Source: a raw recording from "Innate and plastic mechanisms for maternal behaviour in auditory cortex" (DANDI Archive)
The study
The authors image calcium in excitatory or inhibitory neurons of the auditory cortex of female mice during pure tones, recorded pup distress calls and calls morphed in tempo. They ask how much of the cortex's sensitivity to pup calls is innate, and how experience with pups and oxytocin bear on it.

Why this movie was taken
It is one of many recordings collected to compare sound responses across animals and stages of co-housing. Mouse NV65 (C57BL/6) is a virgin female co-housed with a mother and litter while slowed calls were played, imaged in vivo 24 h after she first retrieved pups. Prototypical calls (most common interval between syllables; listed as 71b, 61f and j6a) were played, but sound times are not stored. One grey two-photon panel shows a calcium indicator (type not recorded) in excitatory neurons; a cell brightens as calcium rises with firing. The clip runs 0 to 58.11 s, 228 frames about 0.26 s apart, from raw frames 952-1185 of 1220. A 7-frame (1.8 s) running mean and 1.3 px smoothing blur brief events; flickering grain is photon noise. Contrast is fixed; motion and bleaching are uncorrected. Scale is not recorded; orientation may be rotated or mirrored.

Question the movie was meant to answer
Do excitatory neurons in this field change brightness during a session with prototypical pup calls, and if so which ones and when?

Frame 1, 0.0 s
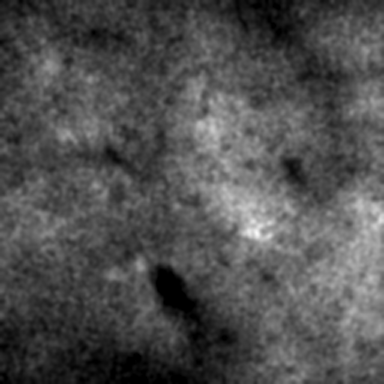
The tissue is auditory cortex of a living virgin female mouse, where excitatory neurons carrying a calcium indicator sit in a dense felt of their own dendrites and axons. When such a neuron fires, voltage-gated channels admit calcium, the indicator binds it and the cell brightens; in other cortical recordings the rise takes a fraction of a second and the decay about a second, as pumps clear the calcium. Sound input reaches these cells from thalamus and neighbouring cortex, while local inhibitory neurons, unlabelled here, usually keep firing sparse and brief. The experiment asks which cells respond to prototypical pup calls a day after this female began retrieving pups.

At this moment the population looks mostly quiet: no cell body stands out as strongly filled, and most signal is a diffuse haze, probably neuropil plus resting indicator. The brightest patch, near the centre beside a broad band of brighter neuropil, could be an active cell, a strongly expressing one, or dense processes; one frame cannot separate these. Blood vessels exclude indicator, so the sharp dark oval and smaller dark gaps are probably vessels cut by the focal plane, with the broader shading cast by vessels above. Small faint dark spots may be nuclei or unlabelled cells.

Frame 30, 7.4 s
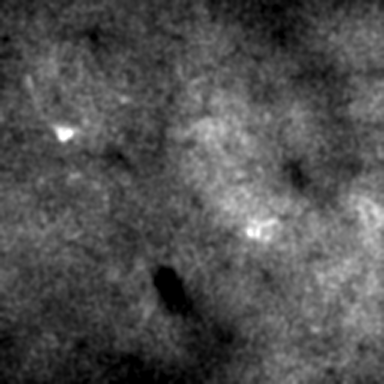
One excitatory neuron has probably just fired, and calcium has jumped inside it. The small, roughly triangular profile on the left, barely above the neuropil at first, starts to climb at about 5.9 s and is strongly bright by 7.4 s. A thin process leading away from it is now visible too, probably a dendrite of the same cell, into which spikes can travel back and open calcium channels. The climb lasts no longer than the 1.8 s averaging, so the true rise may have been abrupt, and a few spikes or a short burst would both fit. Whether a call drove it cannot be told without sound times.

Two weaker changes came earlier. A small round profile at the left margin, level with that dendrite, brightens between about 2 and 3.5 s and is gone by 4.6 s, perhaps another cell with a brief calcium rise, and a faint profile beside the large vessel dims over the first 2 s.

The central patch has sharpened into bright spots and a curved rim, which could be a cell body around a dim nucleus or clustered processes. Fine detail also changed elsewhere, so a slight focus shift may contribute there. Surrounding neuropil did not brighten, so the activity is sparse rather than population-wide.

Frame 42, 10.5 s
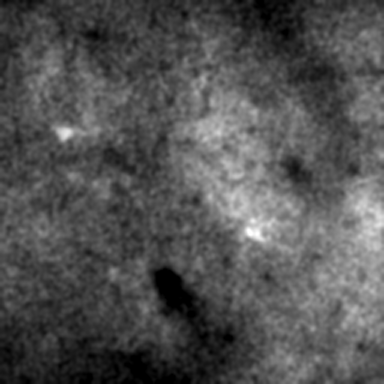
The left neuron is clearing calcium after a short bout, while the felt of processes across the field begins to brighten. The cell body dims mostly between 7.7 and about 8.7 s and its dendrite fades with it. The cell then holds above the neuropil to 10.5 s, which could mean residual calcium, some continued firing or simply bright resting indicator. A small spot between this neuron and the central neuropil band peaks near 8.5 s and is nearly lost by 9.7 s, perhaps a dendrite or small cell active for a moment.

From about 9 s the diffuse signal climbs by about 4% on average, and by more around the smaller vessel. In visual cortex such neuropil signal pools the axons, dendrites and synapses of many cells (PMC5519560), so a modest rise in local fibre activity is the likeliest reading, although calcium in cells out of focus could add to it.

Movement of the tissue through the focal plane is a rival for the finer changes: a process appears on the opposite side of the left cell, the rim of the central patch dissolves, and the smaller vessel blurs. Extra haze could soften a vessel too, and it stays dark and sharp until after the left neuron has dimmed, so firing remains the better explanation of that cell's rise and fall.

No additional cell body lights up strongly.

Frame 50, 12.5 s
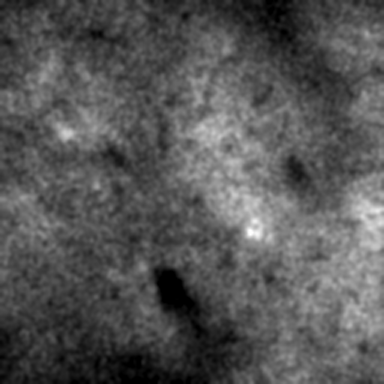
The neuropil goes on brightening across most of the field, so local axons and dendrites are probably more active even though the one clearly firing neuron is losing signal. By 12.5 s the diffuse signal is about 6% above its level at 9 s. It rose first around the smaller vessel and is now climbing fastest around the left neuron, an uneven spread that fits shifting activity better than a change in illumination. With no sound times it could be a response to a call, spontaneous activity or an effect of arousal.

The left neuron holds its brightness until about 11.3 s, then dims and loses its sharp triangular outline by 12.5 s, while the process beside it melts into the neuropil. Calcium clearance explains this simply, though the brighter surroundings also lower its contrast. Over the same second a dark slit, probably a capillary, and the smaller vessel change outline slightly, so a small depth shift may contribute.

The central patch stays bright as its shape changes from a compact streak to spots around a small dim core. Brightness that persists this long favours strong indicator expression or steadily high calcium over a brief response. No other cell body clearly brightens.

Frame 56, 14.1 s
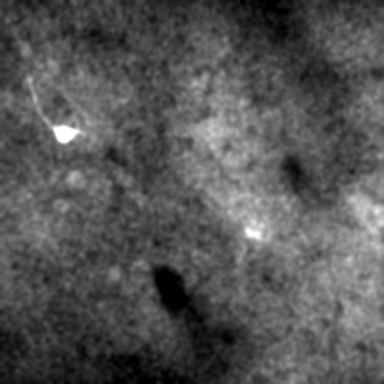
The left neuron is now almost certainly firing strongly, probably in a burst, so calcium floods its cell body. It starts brightening at about 13.1 s, is intense by 13.3 s, and stays at the display's ceiling to 14.1 s; averaging can make such a jump appear up to 0.8 s early. A thin, curved process, probably a dendrite, emerges from the neuropil along with it, and a fainter branch shows on the other side. Spikes travelling back from the cell body and opening calcium channels would light both. Movement explains this poorly: as the cell surges, the vessels and the central patch barely change.

The burst comes at the crest of wider activity. The diffuse neuropil signal peaks near 13 s, around a tenth above its level at 9 s on this side of the field and less elsewhere, and it is already falling by 14.1 s. Light spread from the bright cell cannot account for a rise that began seconds before. Nearby fibres probably became more active first and may have carried the input that drove the burst, though timing alone does not show that.

A small round profile at the left margin, seen in the first seconds, brightens weakly again. Faint round profiles below the left neuron and beside the large vessel become clearer by 14.1 s. They may be cells with weak calcium rises, but the central patch and vessel edges shift slightly by then, so a change of depth could also reveal them. Strong activity remains confined to one cell body, with its link to a call unknown.

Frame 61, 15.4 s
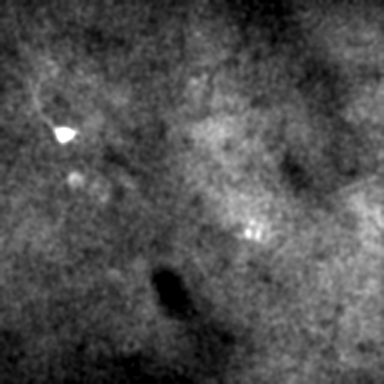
The left neuron still holds high calcium, with its cell body at the display's ceiling through 15.4 s, so continued firing cannot be told from slow clearance of a large load. The bright area shrinks slightly while the right-hand branch vanishes by about 14.8 s and the curved dendrite fades over the last half second. Thin processes can clear calcium faster than the cell body because they have more membrane per volume, but they also leave the focal plane most easily.

The small round cell below it brightens from 14.1 to about 14.8 s, then holds, perhaps because it too is firing weakly. Depth is a strong rival: a fainter ring-like profile emerges beside it, the faint profiles lower down and beside the large vessel fade, the smaller vessel blurs, and the central patch splits into separate spots. That mix of gains and losses suggests tissue motion, so only the left neuron's activity is convincing, and no population-wide response appears.

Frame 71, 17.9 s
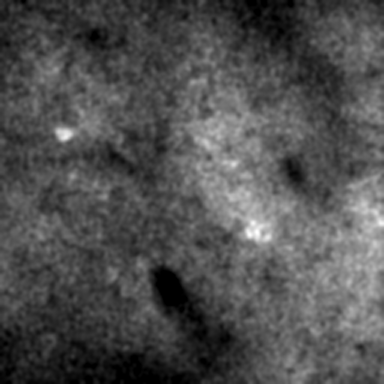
The left neuron has probably slowed or stopped its burst, so its pumps are now clearing calcium faster than spikes admit it. Its saturated core shrinks from 15.4 s, and by about 17.4 s the cell body has dropped below the display's ceiling, though it remains well above the neuropil. The display limit hides the start of this decline, so its true time course cannot be read. The curved dendrite is lost first, by about 16 s, as expected if thin processes clear sooner, although a slight change of depth would also remove it.

A thin, straight process near the margin beyond the smaller vessel stands out from about 15.9 s and has faded again by 17.9 s. A dendrite or axon filling briefly with calcium would look like this, and so would one drifting through the focal plane.

The small round cell below the left neuron dims steadily and nearly merges with the neuropil by 17.4 s, along with its ring-like neighbour. Weak activity that is ending is plausible, and the smaller vessel's slight sharpening means a depth shift may contribute. The central patch stays bright while its spots rearrange. No new cell body clearly lights up.

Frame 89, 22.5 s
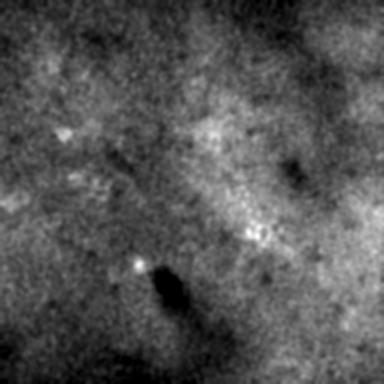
A second excitatory neuron has probably begun firing while the left one goes through another bout. The left cell goes on dimming until about 18.4 s, then brightens quickly, sits at the display's ceiling from 18.9 to about 20.5 s with a short process showing, and dims steadily to 22.5 s, as expected when pumps outpace a weakening burst. The small round cell below it rises with it, stays high from about 19.5 to 20.5 s and then weakens without quite disappearing. A shared input could explain both.

The faint profile beside the large vessel starts rising only at about 20 s and climbs to 22.5 s in two steps as the other two fade. The adjoining vessel edge barely changes, so calcium entry explains this better than focus, although the bright spot could be a dendrite rather than a cell body. Activity is therefore no longer convincing in the left neuron alone, but the cells are staggered.

In the last half second the diffuse neuropil signal steps up by about 3% over much of the field, and a hazy patch appears at the left edge. More active local fibres, with a cell at the edge just joining in, would fit. The clearer ring-like neighbour and the central patch's new dim core could instead reflect a small depth shift.

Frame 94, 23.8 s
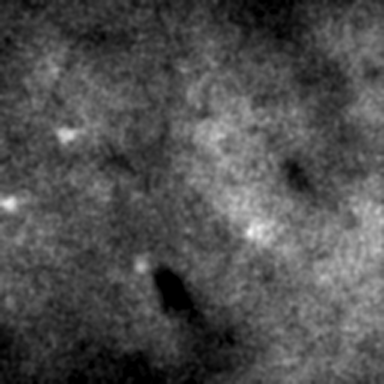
A third excitatory neuron, at the left edge of the field, is probably starting to fire as the one beside the large vessel winds down. The edge cell was a hazy patch at 22.5 s. Its signal climbs most between 22.8 and 23.3 s and condenses into a compact, roughly triangular profile that stays bright to 23.8 s. So fast and large a change, with little change in the surrounding tissue, makes calcium entry much likelier than a depth shift.

The vessel-side profile dims steadily from about 23.0 s, which fits calcium clearance after a short bout. It also turns broader and softer as the central patch loses its dim core, so some of that loss may be tissue motion. The small round cell fades over the same second, and so does its ring-like neighbour.

The left neuron stops dimming and holds a moderate level, perhaps through weak continued firing, while a short process shows again beside it. The edge cell's onset falls on a brief, field-wide neuropil rise of about 3%, which has gone again by 23.8 s. Local fibres therefore seem to have been more active for about a second, while the strong cell-body responses still pass between scattered cells without a shared onset.

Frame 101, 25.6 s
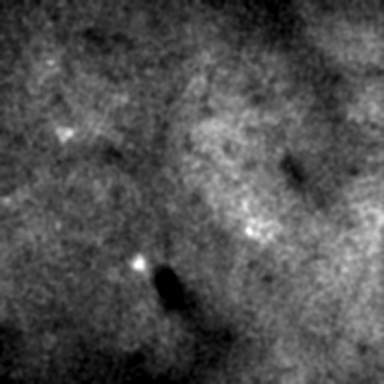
The neuron beside the large vessel has probably started a second, stronger bout of firing, so calcium is surging in again after partial clearance. It dims until about 24.6 s, is still faint at 25.1 s, then brightens steeply to a compact, near-saturated spot by 25.6 s. The vessel next to it hardly changes shape during that rise, which strengthens the case for calcium entry over refocusing, although a cell body still cannot be told from a thick dendrite. The averaging hides the true onset and speed.

The edge cell was already losing signal from 24.1 s and is nearly lost in the neuropil by 25.1 s, as expected if a short burst ended and pumps cleared the load. Tissue motion between 24.6 and 25.1 s, when the vessels change outline and the central patch breaks into sharper spots, may have removed the last of it.

The left neuron holds its moderate level. Activity remains sparse and unsynchronised, with no broad neuropil rise.

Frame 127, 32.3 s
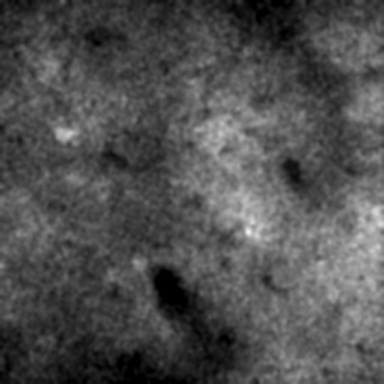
The neuron beside the large vessel completes its bout: firing has probably stopped, and pumps and exchangers have returned its calcium close to rest. Its compact profile grows to a saturated peak at about 26.6 s, shrinks sharply by 27.9 s and is only a faint spot from 28.9 s onward. The adjoining vessel stays in place with little change in outline, so clearance explains this fall better than loss of focus. A decline over roughly two seconds fits a short burst, though averaging stretches it and the display limit hides the true peak.

The left neuron sinks toward the neuropil by about 28.9-30.0 s, then partly recovers by 32.3 s. Weak renewed firing is possible, but its profile has become flatter and fine vessel detail has changed, so a small depth shift could contribute.

The central patch remains bright, again favouring strong expression or steady calcium. No new cell convincingly joins, and the population is quieter than at 25.6 s.

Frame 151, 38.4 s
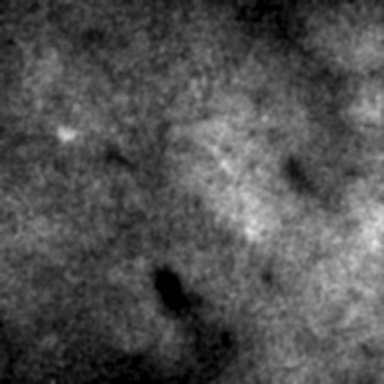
The left neuron has probably gone through another, weaker bout of firing, admitting calcium and then clearing much of it. Its cell body brightens from about 32.8 s to a near-saturated peak around 34.3 s, with a short process at its upper corner, then dims to a low point near 37.6 s and recovers slightly by 38.4 s. Tissue motion may exaggerate the swing, because the nearby dark, probably capillary, slit lengthens at the peak and blurs as the cell dims.

A second, smaller neuron or process probably fired briefly in the same second or two. It is the small round profile at the left margin, level with the left neuron's dendrite, well apart from the edge cell that fired at 23 s. It brightens from about 32.5 s, is clearest at 33.3-34.3 s and is gone by 35.3 s. Most of that duration comes from averaging, so the calcium rise itself was short, and its overlap with the left neuron's bout may be chance or shared input.

The vessel-side neuron stays near rest. A thin streak emerges in the central neuropil by 38.4 s, perhaps a dendrite drifting into focus. No shared population response appears.

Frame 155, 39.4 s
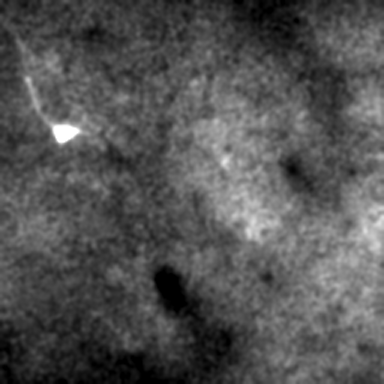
The left neuron has probably fired its strongest burst so far, with calcium rising through both the cell body and a long dendrite. The cell body brightens by 38.7 s and reaches the display's ceiling by 38.9 s; by 39.4 s its saturated area already exceeds that of the 14 s burst. Its curved dendrite is barely traceable at 38.7 s but clear by 38.9 s, continuing more faintly beyond a bright bead that could be a branch point or a bend through the focal plane. A short process on the opposite side strengthens by 39.4 s. Back-travelling spikes opening dendritic calcium channels would explain this near-simultaneous filling, but averaging hides the order of spread.

The dark capillary slit blurs and the central streak breaks down to a spot, mostly after the cell body has saturated, so a depth shift may help reveal the processes but hardly explains the surge.

The neuropil around this neuron brightens by about 5% as it fires, while the tissue far from it hardly changes. Some of that could be the cell's own branches out of focus, and some could be neighbouring fibres that share its input. The vessel-side neuron stays quiet, so one cell body dominates, with no known link to a call.

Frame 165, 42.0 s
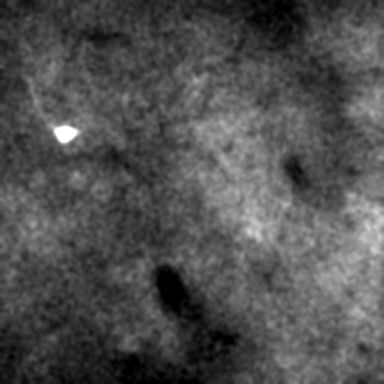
The left neuron has probably passed the peak of its burst, and its pumps are starting to clear a large calcium load. Its curved dendrite stays bright to about 40.2 s, then fades steadily and is only a faint trace by 42.0 s. The process on the opposite side, clearest at 39.9-40.2 s, is essentially gone by 41.2 s. The cell body remains at the display's ceiling, but its saturated area shrinks, mostly after 40.7 s. Losing the processes before the cell body repeats the order seen after the 14 s burst, which fits faster clearance in thin dendrites.

Tissue motion probably adds to it: around 41.2 s the central spot gives way to a thin streak and the smaller vessel sharpens. The small round cell and its ring-like neighbour emerge faintly below over the same period, so refocusing is at least as likely as weak firing. The ring fits a cell body whose nucleus excludes indicator. The vessel-side neuron stays near rest.

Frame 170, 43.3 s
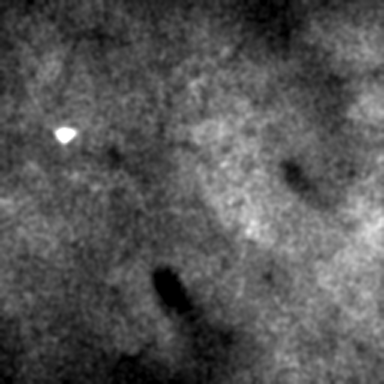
The left neuron still carries a large calcium load, and weak continued firing may be slowing its recovery, while the wider neuropil brightens again. Its cell body stays at the display's ceiling as its saturated area shrinks by roughly a quarter, and the last trace of the curved dendrite melts away by about 42.5 s. The cell body has now been saturated for over 4 s, somewhat longer than after the 14 s burst, so either more calcium entered this time or spikes are still adding some. The display limit hides which.

From about 42 s the diffuse signal climbs by about 3%, more on the side of the smaller vessel than around the left neuron. Light spread from that neuron would do the opposite, so fibres elsewhere are probably becoming more active. A faint profile between the left neuron and the left margin brightens too, and so does the edge cell weakly.

Movement is also present. The small round cell and its ring-like neighbour lose their outlines by about 42.8 s as the smaller vessel lengthens and softens, which strengthens refocusing as the reason those two appeared and could help reveal the faint profiles. The vessel-side neuron stays near rest.

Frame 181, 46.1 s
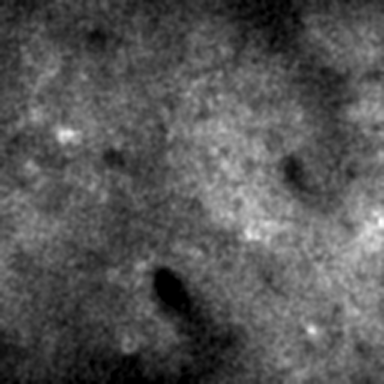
The left neuron has probably stopped bursting, so its pumps are at last drawing down the large calcium load. Its cell body stays saturated but shrinks through 44.5 s, leaves the display's ceiling only after 45.6 s and is moderately bright by 46.1 s. Any weak firing that slowed recovery has therefore probably ended. Its triangular outline is lost as the smaller vessel grows a thin curved tail and the dark capillary slit becomes rounder, so a depth shift may add to the later loss.

Around it, activity is broader than before. The neuropil stays about 5% above its level at 42 s or a little less, and the brightest part shifts from the far side toward the left neuron's side. A compact spot far to the right of the large vessel emerges at about 45.1 s and is strong by 46.1 s, while the faint profile between the left neuron and the left margin, which peaked near 43.8 s, peaks again. Calcium entering several small cells or dendrites during a spell of raised local input would produce this combination, and the compact spot rises without a matching loss of background detail. A depth shift could still contribute.

The dim-centred ring that slowly clears below the large vessel, probably a cell body around its nucleus, and the faint patch beside that vessel's upper end may owe more to movement. Whether a call lay behind this wider activity cannot be told.

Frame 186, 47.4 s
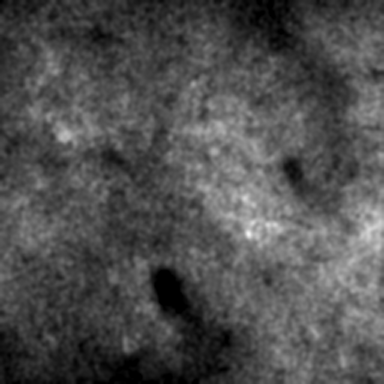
The left neuron is probably completing its recovery, and the wider activity of the last few seconds is subsiding with it. Pumps and exchangers bring its calcium down toward rest, and by 47.4 s its cell body is only a soft spot above the neuropil. It loses its right flank first, by about 46.8 s, and the dark capillary slit beside it stretches into a diagonal streak, so a slight depth shift may contribute.

The compact spot far to the right of the large vessel holds until 46.3 s, then fades quickly and is nearly lost by 47.4 s. Its whole appearance lasts little longer than the averaging, so a calcium rise of under a second in a small cell or dendrite would explain it, although a momentary shift in depth could do the same. The faint profile between the left neuron and the left margin fades alongside it, and the diffuse neuropil signal drops by about 6% across most of the field. A shared loss of input is a simple reason for all three. The smaller vessel also loses its curved tail and the right-edge spot fades, so movement may add something.

The central patch stays bright around a dim core, and no new cell convincingly fires.

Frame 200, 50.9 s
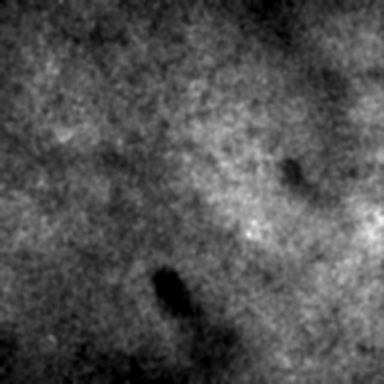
The excitatory cell bodies are near rest, and the left neuron has almost finished clearing the calcium from its burst. It stays a soft spot above the neuropil to about 49.2 s, then fades to a flat, faint profile by 50.9 s without any new surge. The vessel-side neuron also stays near rest.

The neuropil, after reaching a low at about 48.4 s, recovers by about 3%, and by about 5% from the central band across to the right edge. The bright patch at the right edge gains signal from about 49.7 s as part of this wider rise, so more active fibres there are a likelier cause than one cell firing. Focus is a rival for its finer shape, since over the same period the smaller vessel extends an oblique dark tail and a dark spot to its right sharpens. The central patch loses its right-hand part, leaving a compact bright cluster, which could also follow from a slightly different depth.

The neuropil thus changes without any cell body visibly joining in, perhaps because the active fibres belong to cells elsewhere.

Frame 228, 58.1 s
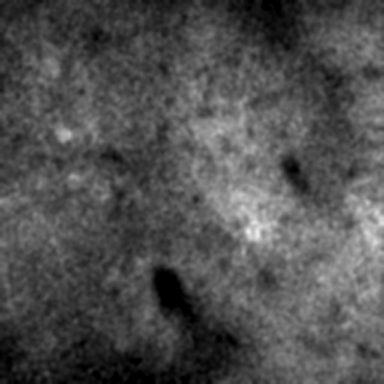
The edge cell, or a process at the same margin, has probably fired a brief burst, and the left neuron has then fired weakly. The edge profile first shows as a faint streak at 53.2 s and is intensely bright by 54.5 s, with a thin process pointing inward. It dims by 55.8 s and is only faint by 56.8 s, as expected if pumps cleared a short calcium load. The large vessel hardly changes during this rise, so calcium entry is more likely than focus alone, although part of the cell may lie outside the field.

A tiny spot near the opposite margin, beyond the smaller vessel, lights up in the same few seconds. It appears at about 53.5 s, is brightest at 54.8 s and is gone by 56.8 s. A small cell or a dendrite with a brief calcium rise is likely, and its overlap with the edge cell could be shared input or coincidence.

The left neuron stays faint until 54.8 s, brightens quickly to about 56.3 s and holds a moderate level to 58.1 s. Weak renewed firing is the better explanation, because the rise is as steep as the averaging allows and background detail is steady. The small round cell becomes clearer by 56.8-58.1 s, and so does its ring-like neighbour, so a slight depth shift may contribute to those.

The recording ends with sparse, staggered activity and no broad neuropil rise at this time. Without sound times, none of it can be assigned to pup calls.

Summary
Excitatory neurons of the auditory cortex admit calcium through voltage-gated channels when they fire, and pumps and exchangers then clear it. Here strong cell-body activity was sparse and staggered. The left neuron dominated. It probably fired at about 6-7.7 s, with a rise no slower than the averaging, and strongly from 13.1 s, when its cell body and a curved dendrite filled with calcium. Another bout saturated it at 18.9-20.5 s and a weaker one peaked at about 34.3 s. A long burst began at 38.7 s and kept it saturated until about 45.6 s, and a small rise followed at 55-56.3 s. The neuron beside the large vessel rose in two steps at 20-22.5 s and again from 25.1 s, peaking at about 26.6 s. The left-edge cell or process rose at about 23.3 and 54.5 s. Smaller profiles lit up briefly: one at the left margin level with the left neuron's dendrite (about 2.8 and 33.5 s, weakly at 13 s), one far to the right of the large vessel (46.1 s), and one at the margin beyond the smaller vessel (54.8 s). The small round cell brightened at about 14.8 and 19.5 s. The central patch stayed bright throughout, probably through strong expression or steady calcium.

The neuropil was not silent. Its diffuse signal rose by roughly 3-8% over much of the field at about 10-14 s, 22-23 s and 42-46 s, around the left neuron at about 40 s and around the smaller vessel at about 51 s. These rises spread unevenly, which fits pooled activity of local fibres better than a change in illumination. Tissue motion was mostly slight, with the clearest loss of background match near 42.5 s.

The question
The movie answers this partly. Some excitatory neurons do change brightness: the left neuron clearly and repeatedly (15.4 and 43.3 s show it saturated, against 0.0 and 50.9 s), the vessel-side neuron convincingly (25.6 s, against 15.4 and 43.3 s), and the edge cell convincingly as calcium though it may be only part of a cell (23.8 and 54.5 s). The three brief small profiles are probable, but could be dendrites. The small round cell is plausible; the ring-like cell and the faint profile between the left neuron and the margin are uncertain because depth may contribute. The right-edge patch mostly follows the surrounding neuropil. Most cell bodies show no convincing response, although averaging could hide weak, brief ones. Without sound times, no event can be tied to a pup call. Field-wide fluctuations of similar size occur in another recording from this mouse and in a pup-naive mouse, so they are no sign of experience, and one recording cannot speak to innateness or oxytocin.

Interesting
1. The left neuron's dendrite brightened with its cell body and faded first at both 14 and 39 s. This could mean back-travelling spikes followed by faster clearance in a thin process. I am moderately sure of the order, less of the cause, because focus shifts and display saturation interfere. Fast, unsaturated volume imaging with a calcium-independent label would test it.

2. The left neuron's two largest bursts came close to neuropil rises, the first about a second after the diffuse signal had nearly peaked, and the second one stayed saturated for nearly 7 s. It could be recruited by a wave of local input, responding to call bouts, firing spontaneously or handling calcium abnormally. The neuropil rise before the first burst is clear, but over the whole clip the link between neuropil and this cell is weak and other bouts lacked it. Silent trials, cell-attached recording and aligned sound times would separate these.

3. The small round cell's brightness followed the left neuron's (correlation 0.58, higher than at any of 198 time shifts), mainly through the bouts near 14 and 19 s, while its ring-like neighbour did not follow it. Shared input or a connection is therefore more likely than refocusing alone. I have only modest confidence, since few bouts were seen and the small cell did not clearly join those at 34 and 39 s. Motion-corrected correlations over many trials, then paired recording or single-cell stimulation, would test it.

